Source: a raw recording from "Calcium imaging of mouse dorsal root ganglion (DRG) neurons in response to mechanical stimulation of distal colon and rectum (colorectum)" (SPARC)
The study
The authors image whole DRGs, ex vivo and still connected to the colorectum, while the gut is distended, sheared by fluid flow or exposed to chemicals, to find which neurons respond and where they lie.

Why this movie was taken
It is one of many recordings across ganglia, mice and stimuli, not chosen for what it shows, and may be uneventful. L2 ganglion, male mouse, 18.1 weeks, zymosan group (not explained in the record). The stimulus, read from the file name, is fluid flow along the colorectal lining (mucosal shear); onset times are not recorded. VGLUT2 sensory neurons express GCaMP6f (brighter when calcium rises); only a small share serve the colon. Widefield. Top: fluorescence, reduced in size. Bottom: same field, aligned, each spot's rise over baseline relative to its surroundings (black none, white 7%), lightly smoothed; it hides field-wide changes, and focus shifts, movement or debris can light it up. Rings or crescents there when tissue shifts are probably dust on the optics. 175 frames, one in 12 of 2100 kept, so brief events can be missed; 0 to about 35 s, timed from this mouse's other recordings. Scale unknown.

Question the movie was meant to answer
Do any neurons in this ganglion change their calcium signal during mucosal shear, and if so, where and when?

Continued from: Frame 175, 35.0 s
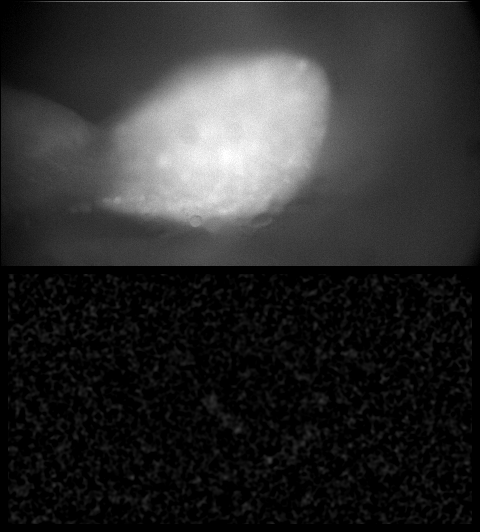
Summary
Shear on the colonic lining should drive spikes from sensory endings into DRG somata, where calcium entry brightens GCaMP6f until pumps and stores clear it. Most neurons here stayed quiet while a few signalled in a staggered sequence. A cell near the lower margin was active from the start, peaked at 1.2 s and had mostly faded by 4.8 s. A flank neuron fired a short bout (peak 4.4 s), climbed again from 8 s, jumped by 10.1 s, held a plateau to about 20.3 s and cleared by about 26 s. A second lower-margin cell peaked at 8.9 and 9.9 s. A probable neighbour of the flank neuron rose from about 18.1 s and peaked at 19.9 s, and a weak cell deeper in the ganglion probably fired at 19.3 s. A deeper neuron stirred from about 21.3 s, peaked near 24.7 s and faded by about 28.5 s. Last, an upper flank neuron, well away from the plateau soma, peaked at 29.8 s and halved by 31.2 s. By 35.0 s the ganglion was near rest.

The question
Partly answered. Calcium changed clearly in five neurons and probably in two more. The first lower-margin cell is bright at 0.0 s, the second at 8.9 s, the flank neuron at 12.5 s, its probable neighbour beside it at 19.9 s, the weak deeper cell at 19.3 s, the deeper neuron near 24.5 s and the upper flank cell at 29.6 s; 35.0 s shows near rest. Whether shear caused any of this is not answered: onset is unknown, the first cell was already active, and the timings differ. In one recording of this ganglion during probable distension, a soma at the flank neuron's site was also strongly active; in another it was not. Its activity is therefore not specific to shear. Colonic supply was not tested, and field-wide changes are hidden.

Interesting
1. The flank neuron held its calcium high for about 10 s, then took about 5 to 6 s to clear it. The unclipped fluorescence shows a true plateau, not a hidden decay. L2 would be reached by the splanchnic nerve, where mouse mucosal afferents are rare (about 4% of mechanosensitive afferents), generally silent at rest and brief in their response to stroking (PMC6288476). Tonic spontaneous firing, another afferent class or poor calcium clearance are therefore serious alternatives. Repeated timed shear, recording from its axon and blocking the colonic nerve would separate these.

2. The probable neighbour brightened late in the plateau, while the flank soma stayed level, so scattered light from that soma does not explain it. In other work, colonic inflammation raised neuron-to-neuron coupling in mouse DRG from 0.7% to 12.1% of neurons (PMC4602093), so one soma might recruit another; shared input or coincidence is also possible. Confidence in coupling is low. Confocal imaging, a gap-junction blocker and stimulation of one cell would test it.

3. Different neurons peaked at different times, the deeper cell rising as the flank neuron waned and the upper flank cell firing last. This could reflect endings reached at different moments, different thresholds or independent bursts. The sequence is fairly secure, its meaning is not. Repeated trials with no-flow controls and mapped receptive fields would show whether the order recurs.

